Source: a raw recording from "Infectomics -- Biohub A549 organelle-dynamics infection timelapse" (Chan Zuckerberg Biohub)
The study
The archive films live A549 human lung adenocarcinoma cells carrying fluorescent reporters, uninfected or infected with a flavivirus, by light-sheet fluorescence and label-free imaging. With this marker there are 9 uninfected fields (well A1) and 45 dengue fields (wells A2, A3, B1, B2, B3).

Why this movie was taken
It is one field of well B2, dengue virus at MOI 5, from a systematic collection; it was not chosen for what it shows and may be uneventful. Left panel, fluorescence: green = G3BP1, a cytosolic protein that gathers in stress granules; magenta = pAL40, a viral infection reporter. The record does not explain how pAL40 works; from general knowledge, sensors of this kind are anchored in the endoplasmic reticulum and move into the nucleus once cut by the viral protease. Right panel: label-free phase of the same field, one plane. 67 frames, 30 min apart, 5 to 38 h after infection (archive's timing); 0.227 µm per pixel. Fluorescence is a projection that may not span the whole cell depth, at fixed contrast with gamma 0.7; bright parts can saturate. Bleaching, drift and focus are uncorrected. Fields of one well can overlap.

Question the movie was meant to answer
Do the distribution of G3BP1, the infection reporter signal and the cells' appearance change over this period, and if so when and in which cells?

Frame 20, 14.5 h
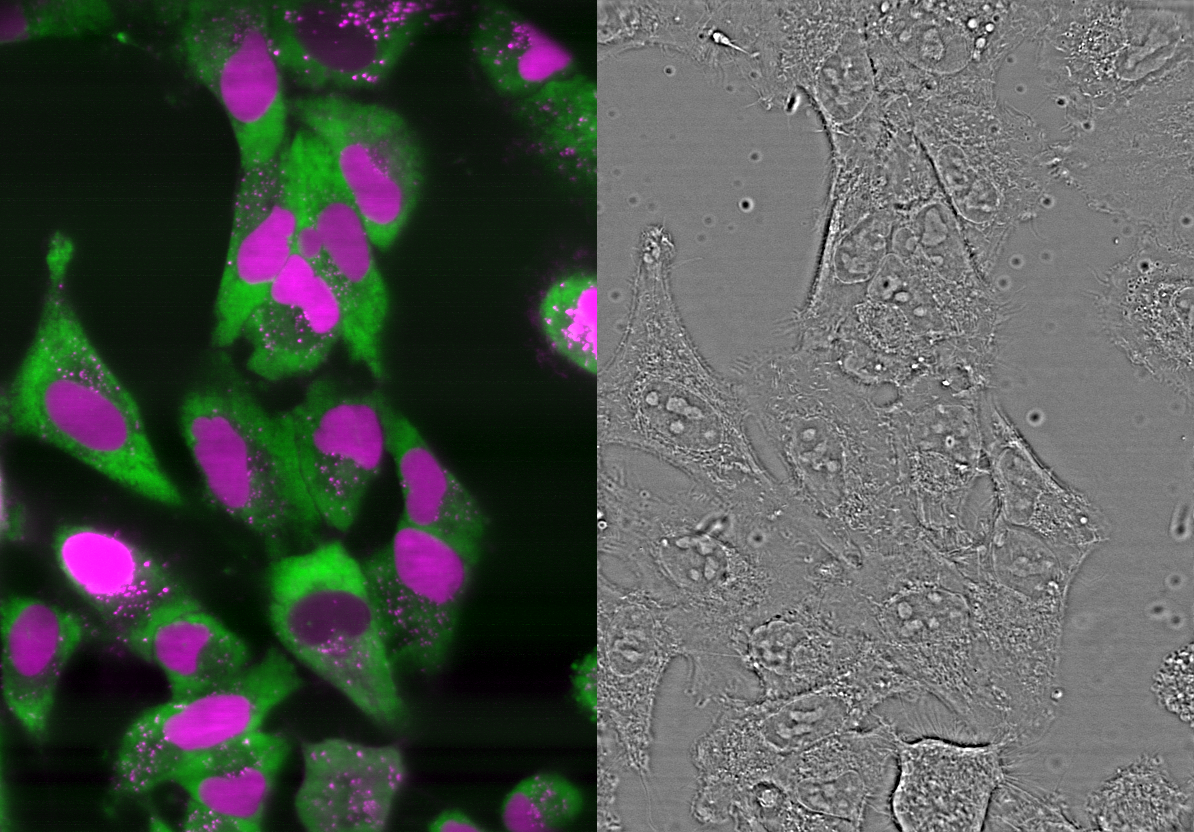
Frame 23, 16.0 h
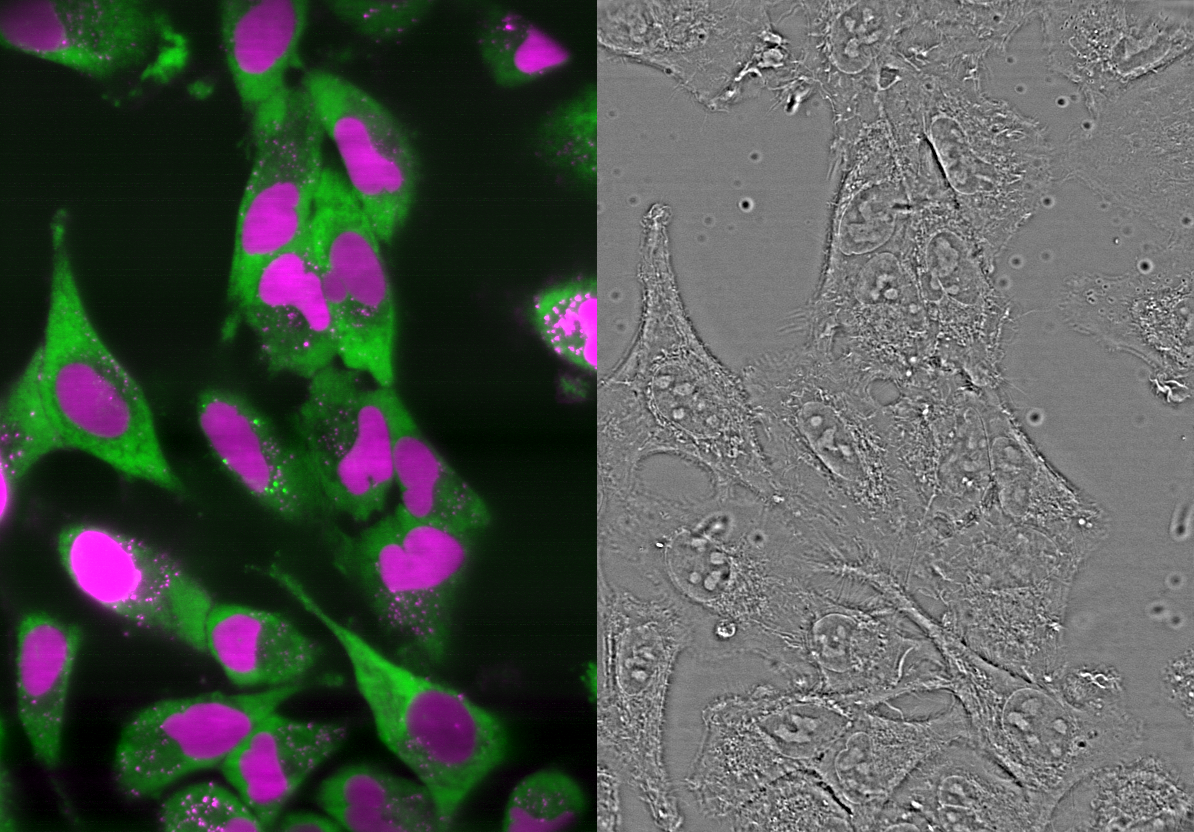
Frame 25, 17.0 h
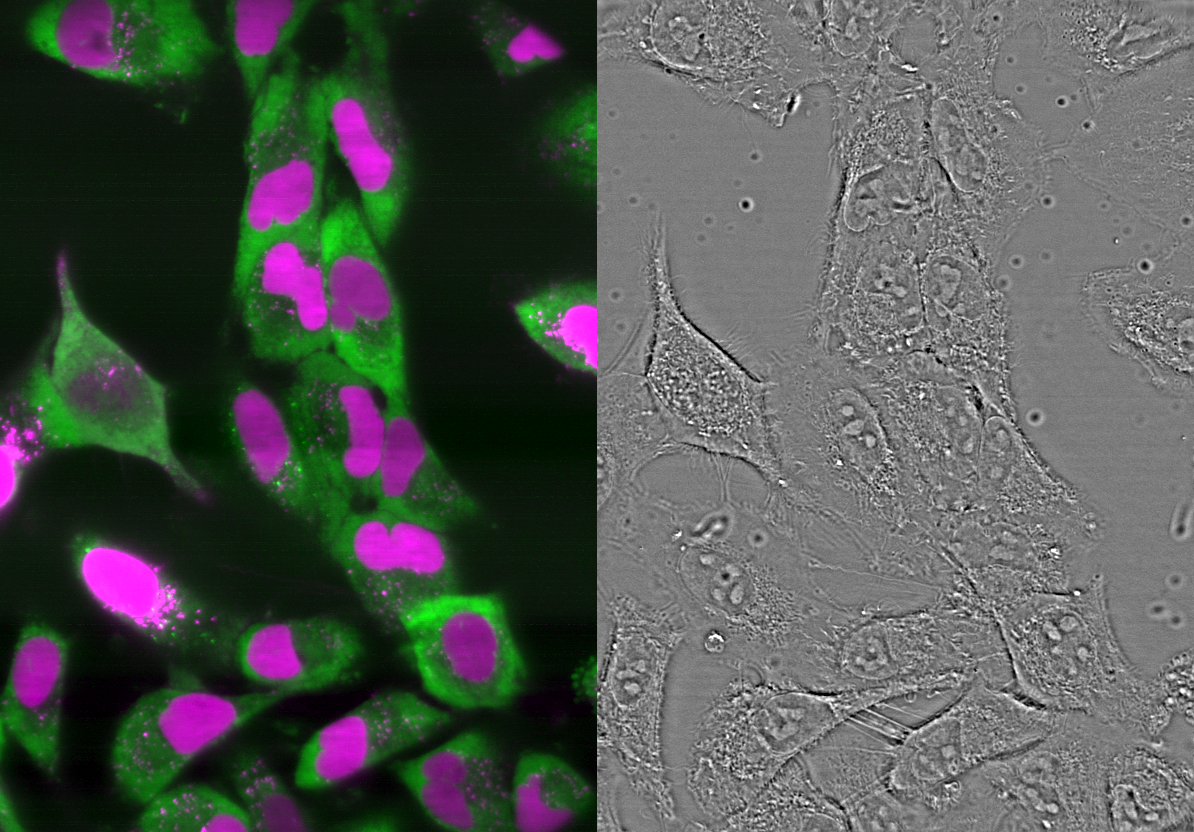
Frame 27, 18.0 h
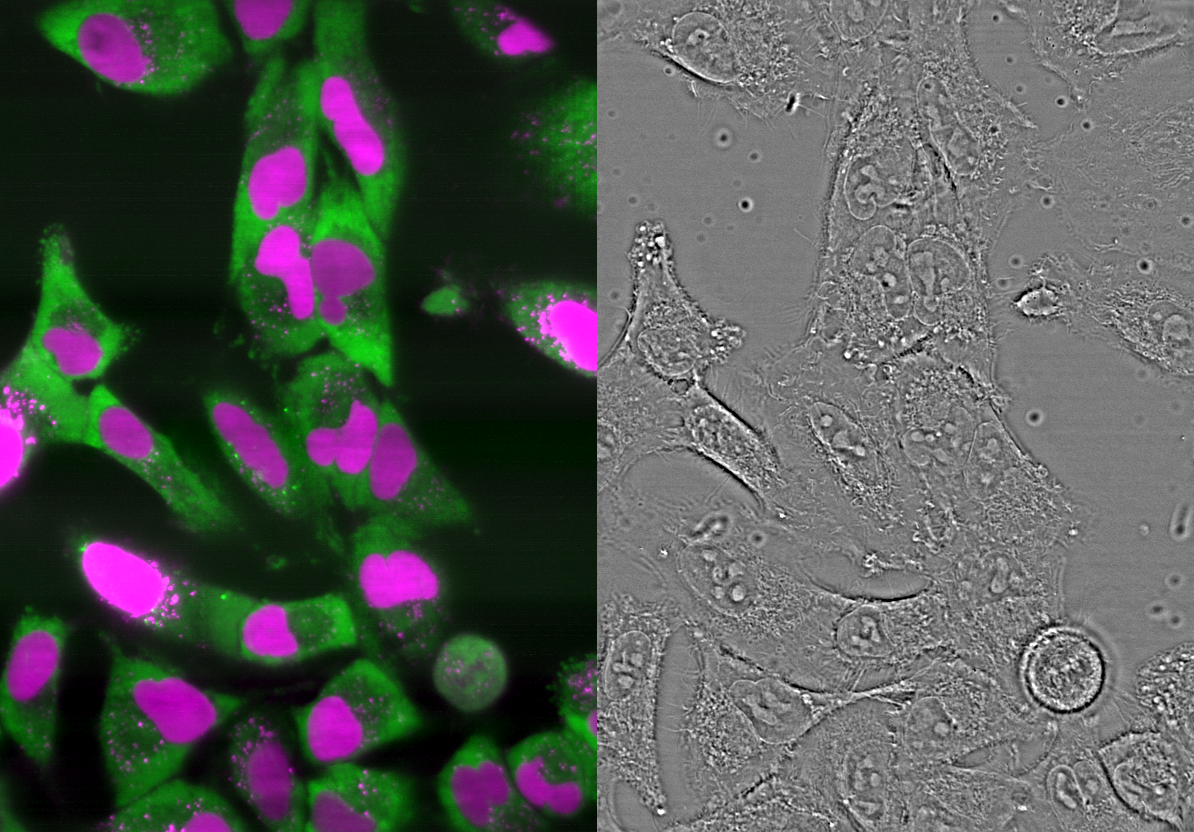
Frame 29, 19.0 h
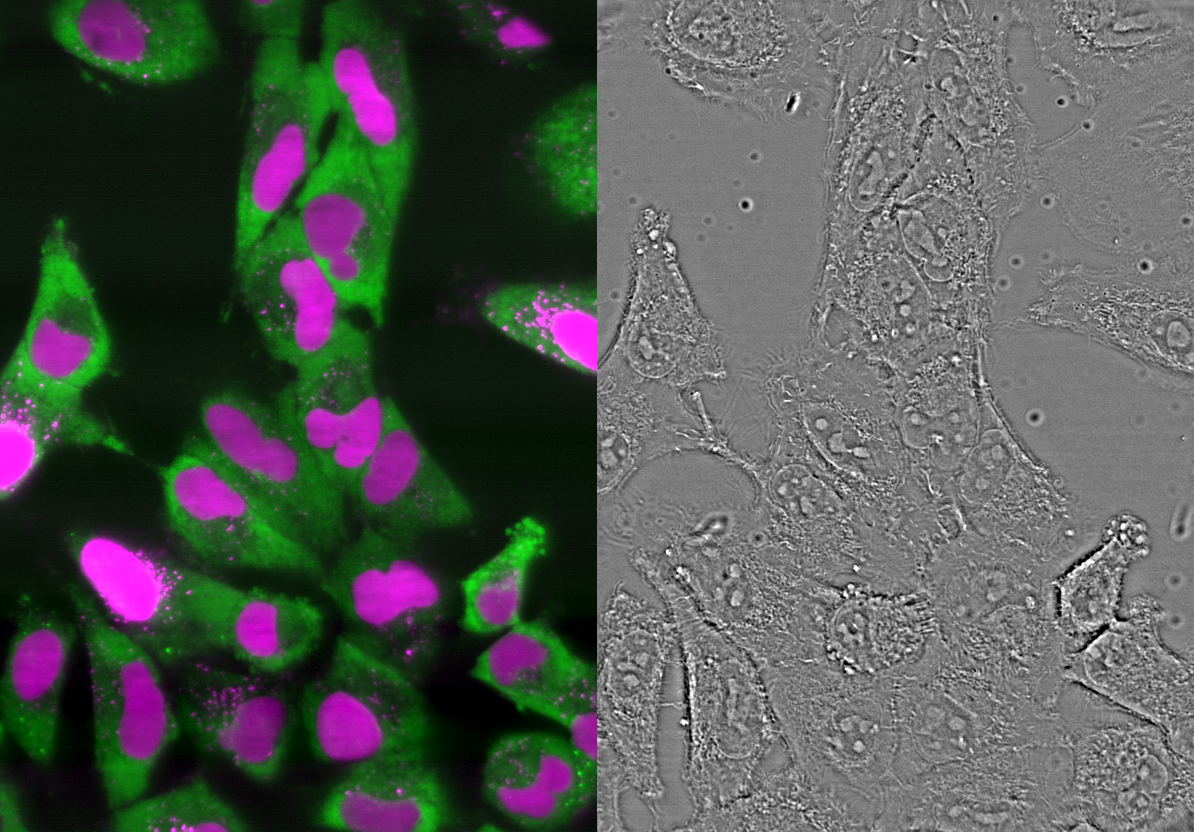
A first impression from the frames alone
The first cell to make granules appears to keep a weak nuclear reporter and to survive to the end. Seen: this cell forms G3BP1 foci at 15 h and loses most by 19 h. Following its long, then waisted, nucleus suggests that it is the oval-nucleus cell beside the debris at 28.5 h and the partner of the triangular cell at 34-38 h. From about 19 h its nuclear pAL40 is among the dimmest nearby. It is still spread at 38 h with few foci, while many neighbours die. Inference: an early, brief translation block might have limited viral protein synthesis, so the transient granules could mark partial protection. One cell cannot establish this, and its reporter expression may simply have been low.

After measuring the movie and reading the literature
Early granules alone do not mark protected cells
One dengue-exposed cell briefly formed protein granules about 15 hours after infection and was still attached at 38 hours with a moderately dim infection signal, but of seven early granule-forming cells whose end was read by eye only three lasted, so protection is not shown, although a small later drop in the infection signal remains possible.

The decisive test of protection, survival of early granule formers against matched granule-free cells over all 45 dengue fields, was not run. What follows rests on five dengue fields and one uninfected field.

The first reader's observation holds. The cell, a daughter of a division at about 8.5-9 h, can be followed without a swap to 38 h. Its strongest G3BP1 spot jumps from 0.10 to 0.385 in one frame at 15 h and is back to 0.10 at 19 h, while its sister stays at or below 0.126. The uninfected movie gave one stray hit.

Its infection reporter was not weak when granules appeared: it had doubled to 0.49, a little below the field median (9 of 21 from the dim end at 16 h). It then stopped rising, fell to 0.32 at 25 h (3 of 23), partly recovered and ended at 0.28.

Protection is not supported. Among seven early granule formers whose end I read by eye, three were present at 38 h and four were dead or degenerating. In the same field, a cell with foci at 16.5-18.5 h and a saturated reporter died at about 32.5 h. The sister had no early foci, stayed brighter and was alive at the end. The A3 cell with many foci rounded by 21 h and died. No baseline death rate was counted, and seven cells cannot exclude a modest benefit.

One measurement leans against calling the granules irrelevant. Compared with same-movie neighbours of similar reporter level, later reporter change was lower in 10 of 13 tracks at 4 h, 9 of 9 at 6 h and 7 of 7 at 8 h. Mean ratios were 0.88, 0.82 and 0.84, none significant (p=0.12, 0.10, 0.30). The tracks are automatic and not all independent, and the sign count is post hoc. A mild brake on reporter accumulation is therefore open; its cause is untested.

The projection is unlikely to have created the foci, which last seven to eight frames around one nucleus and are absent from the sister. It could have contributed to the later dimming, which coincides with a narrow, waisted nucleus and may reflect depth coverage. General bleaching is unlikely: matched neighbours changed by 1.01-1.05.

The record reports none of this. The nearest paper opened, PMC5225315, cites few, sporadically oscillating granules in dengue-infected Huh7 cells, so the event is of a known kind. What is left as new is a small fate count and an unproven reporter trend.

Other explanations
1. Early foci accompany slower later reporter accumulation, without deciding survival (about 40% real; compatible with the best explanation). For: the focal reporter stops rising at onset; relative change 0.88 at 4 h (n=13 tracks, p=0.12), 0.82 at 6 h (n=9, p=0.10), 0.84 at 8 h (n=7, p=0.30), with the sign counts above. Against: tracks are automatic, mostly not checked by eye, some may be fragments of one cell, losses shrink n, the sign count is post hoc, and onset-selected cells may regress to the mean.
2. Granules mark partial protection (about 8%). For: the focal cell. Against: 4 of 7 early focus-formers lost; granule-free sister survived.
3. Low inherited reporter expression (about 10%). Against: sister brighter; focal cell mid-ranked at onset.
4. Optical cause of the later dimness: waisting, flattening, z coverage (about 35% contributes). For: dip coincides with the narrow waisted nucleus, partial recovery to 0.45 at frame 54. Against: neighbours' matched median change 1.01-1.05, so not general bleaching.
5. Identity swap (under 5%).
6. Foci are bleed-through, debris or projection artefact (under 5%): green, around one nucleus, lasting 7-8 frames, absent from the sister in the same frames.

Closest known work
PMC5225315 (Roth et al. 2017, mBio; opened, selected passages only) is the nearest paper opened. It reports host translation repression with continued viral synthesis and no stress granules in dengue-infected Huh7 by eIF3B staining, and cites the authors' earlier finding of few, sporadically oscillating granules in dengue-infected Huh7. Same: transient, sparse granules in dengue infection. Differs: A549, live G3BP1, sister and fate comparison. Left as new: only a small fate count (3 of 7) and a non-significant reporter trend; the passages read do not link granules to single-cell fate.
Not opened, abstracts or openings only: PMC6613768, PMC11236161 and PMC8857493 (flaviviruses limit or disassemble granules); PMC4823927 (dengue, PERK, autophagy and protection from death); PMC8976915 (granule-like structures in bystander cells).

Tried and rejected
First focus detector was too permissive; replaced by one calibrated on the focal cell before and during its foci and on its sister, with one uninfected control. Single-frame hits (e.g. frames 7, 11) not counted. Integrated reporter dropped (split nuclei). Unmatched frame-22 comparison replaced by an onset- and reporter-matched one. Automatic end-of-track not used as death. A bright saturated nucleus cannot test a plateau, so it is excluded from a check. A check failed (missing module); a check returned nothing and was redone in checks.

